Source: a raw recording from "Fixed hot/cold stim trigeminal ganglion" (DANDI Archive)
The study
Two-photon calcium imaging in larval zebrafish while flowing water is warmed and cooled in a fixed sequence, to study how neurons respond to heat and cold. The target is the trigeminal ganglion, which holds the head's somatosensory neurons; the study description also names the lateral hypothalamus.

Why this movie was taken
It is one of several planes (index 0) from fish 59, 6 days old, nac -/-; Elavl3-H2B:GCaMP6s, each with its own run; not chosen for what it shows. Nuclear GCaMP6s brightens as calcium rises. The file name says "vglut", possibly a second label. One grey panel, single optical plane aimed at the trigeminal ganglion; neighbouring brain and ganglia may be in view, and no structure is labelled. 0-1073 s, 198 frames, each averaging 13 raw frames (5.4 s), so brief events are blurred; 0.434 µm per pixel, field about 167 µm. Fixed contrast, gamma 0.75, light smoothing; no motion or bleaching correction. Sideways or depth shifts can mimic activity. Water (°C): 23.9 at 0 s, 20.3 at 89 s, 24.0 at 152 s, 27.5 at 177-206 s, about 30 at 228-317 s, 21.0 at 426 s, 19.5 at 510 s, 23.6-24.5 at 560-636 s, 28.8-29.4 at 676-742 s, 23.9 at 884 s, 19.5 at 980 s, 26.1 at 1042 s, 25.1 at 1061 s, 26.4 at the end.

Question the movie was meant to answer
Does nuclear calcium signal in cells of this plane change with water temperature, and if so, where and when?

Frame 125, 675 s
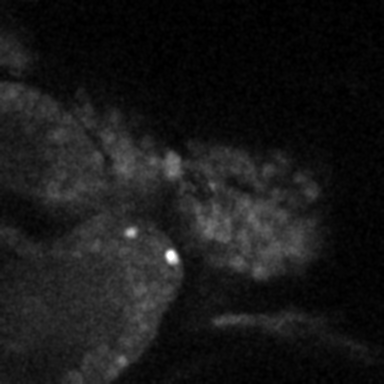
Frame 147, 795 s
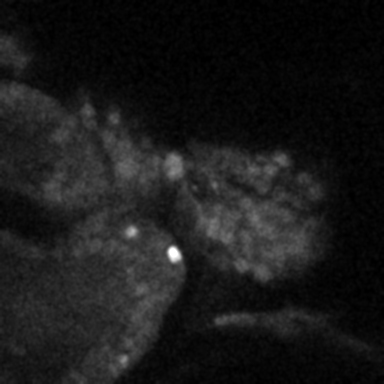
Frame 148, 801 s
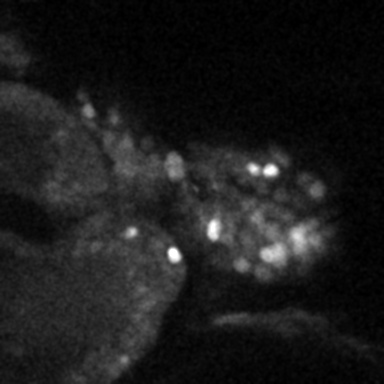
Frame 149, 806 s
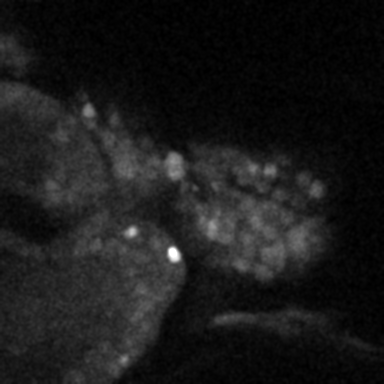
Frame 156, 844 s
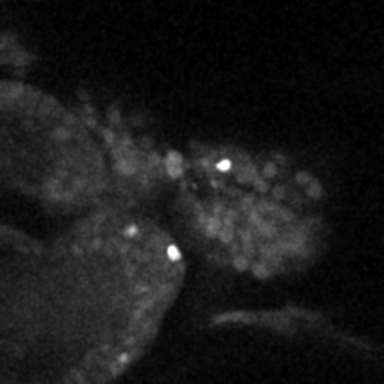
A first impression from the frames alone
The largest burst comes during cooling and joins the heat-active and cooling-active groups. Between 795 and 801 s, far-cluster neurons, the brain-facing neuron and two adjoining strip neurons jump together, then mostly collapse by 806 s, while quiet nuclei and the bright brain cells keep their places. The water is near 27 °C and falling. The main cluster's flares had been weakening from 648 to 746 s, yet here they are about twice as strong as any earlier one, so loss of reporter or of the cells' ability to fire does not explain the weakening; reduced drive or channel desensitisation in the skin does. A struggle or touch is the simplest trigger, which would make some of these neurons polymodal.

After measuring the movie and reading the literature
One burst joins warm-active and cooling-active neurons
Once, while the water was cooling, head neurons that usually fire in warm water and two neurons that usually fire during cooling lit up together for a few seconds; a small twitch or touch is the likeliest cause, but that was not tested and chance overlap is possible.

What could not be tested comes first: no tail recording, touch pulse or raw 0.42 s frame was available, so the trigger and any polymodality are inference from one event.

At 801 s, with water near 27 °C and cooling, the far cluster, the neuron facing the brain and two adjoining strip nuclei brighten in one averaged frame and mostly fade in the next. dF/F reaches 2.3-2.7, 1.9 and 4.2, against noise of 0.05-0.08, with brain tissue flat. This is 1.6 times the far cluster's largest earlier burst and 2.7 times the brain-facing cell's. Quiet nuclei keep their structure apart from slight movement, so shift or focus does not make it. Averaging 13 raw frames cannot create the brightening, but it hides onset order and could make events seconds apart look simultaneous. Clipping makes the peaks lower bounds.

The pair are cooling-active: both fire at about 855 s and the right one also at 396-470 s. They join 1 of 19 main-cluster bursts in this movie. They and a neighbour start rising one frame before the far cluster.

Temperature alone is a poor trigger: 0 of 5 other runs burst at this time. Of 72 main-cluster bursts in six movies, 69 come at 25 °C or warmer; frame 148 is the only one in falling water below 29 °C.

Movement is the best candidate, at about one in two. The brain shifts 0.23 µm, more than in its ten neighbours, and 62 of 68 bursts lie above median displacement, though warmth contributes. Matched to neighbouring frames the link holds at p<0.05 in 3 of 6 movies; strip-only activity shows none. The pair's event also fades as fast as the far cluster's, unlike its own cooling responses. Against this, burst size does not follow displacement in any movie, only 17 of 68 bursts exceed the 95th percentile, and four frames here move as much without a burst. Chance overlap remains: within this busy cooling window the coincidence has p of 0.06.

The burst does exclude loss of reporter or of firing capacity as the reason for earlier weakening. It does not show channel desensitisation in the skin; adaptation or less movement fit equally.

The nearest opened paper, PMC10423815, shows touch responses in both trigeminal and anterior lateral line neurons, and spontaneous trigeminal peaks. The cluster is unlabelled and could be either ganglion. What is left as new is one joint burst that includes two cooling-active cells, and a caution that warm-water bursts in this cluster may partly reflect movement.

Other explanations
Chance overlap of a cooling-evoked strip event with an isolated main-cluster burst: about 0.3. For: strip jumps in 7 of the 18 frames 143-160; the pair was already rising at frame 147; circular-shift p for the overlap is only 0.06 in that window (0.04 in frames 139-165, 0.01 over the whole movie). Against: both groups peak in the same frame at their movie maximum, and the pair decays unusually fast.
Cooling-off or rebound response of warm-active cells: about 0.08. For: 8 of 72 bursts fall in cooling. Against: absent at this time in three other planes of the fish under nearly the same ramp.
Unlogged local temperature or flow pulse: about 0.09; untestable here; a flow pulse would merge with the mechanical account.
Image shift or focus artefact: about 0.03. Nuclei brighten 3- to 5-fold while neighbours and brain stay flat.
Weakening: the strong later burst excludes loss of reporter or of firing capacity (shown). Channel desensitisation is not singled out; adaptation or fewer movements fit equally, and none was tested.

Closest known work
Nearest opened: PMC10423815. Calcium imaging in paralysed 4-day larvae: head touch drives both trigeminal and anterior lateral line neurons, which lie in adjoining ganglia, and trigeminal cells show strong spontaneous peaks of unknown source. Differs: no temperature change, no movement. Left as new: two cooling-active strip cells joining one burst of a warm-active cluster, a single event.
PMC12633415 (opened): trpa1b-expressing trigeminal neurons of larvae respond to irritant and noxious heat. Differs: no cooling or mechanical stimulus.
PMC6947483 (opened): motor copies suppress lateral-line hair-cell output during fictive swimming; if the cluster is lateral line this speaks partly against movement-driven firing. Differs: paralysed fish, posterior lateral line.
PMC5985529 (heat-evoked swimming): could not be opened; seen only as a citation.
PMC7272120 (not opened; abstract): mouse polymodal C-fibres signal warm and cool.

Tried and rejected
Image shift as the cause: rejected. Registration on the whole field was biased by the burst, so brain-only registration was used. Stimulus lock: rejected, 0 of 5 runs. A first displacement test (Mann-Whitney, p<0.05 in 6 of 6) did not control for drift or warmth; the neighbour-matched test is weaker (3 of 6). Burst size against displacement: no relation in 6 of 6. Skin line: p<0.05 in 2 of 6. The neck neuron's frames 151-152 event is separate.

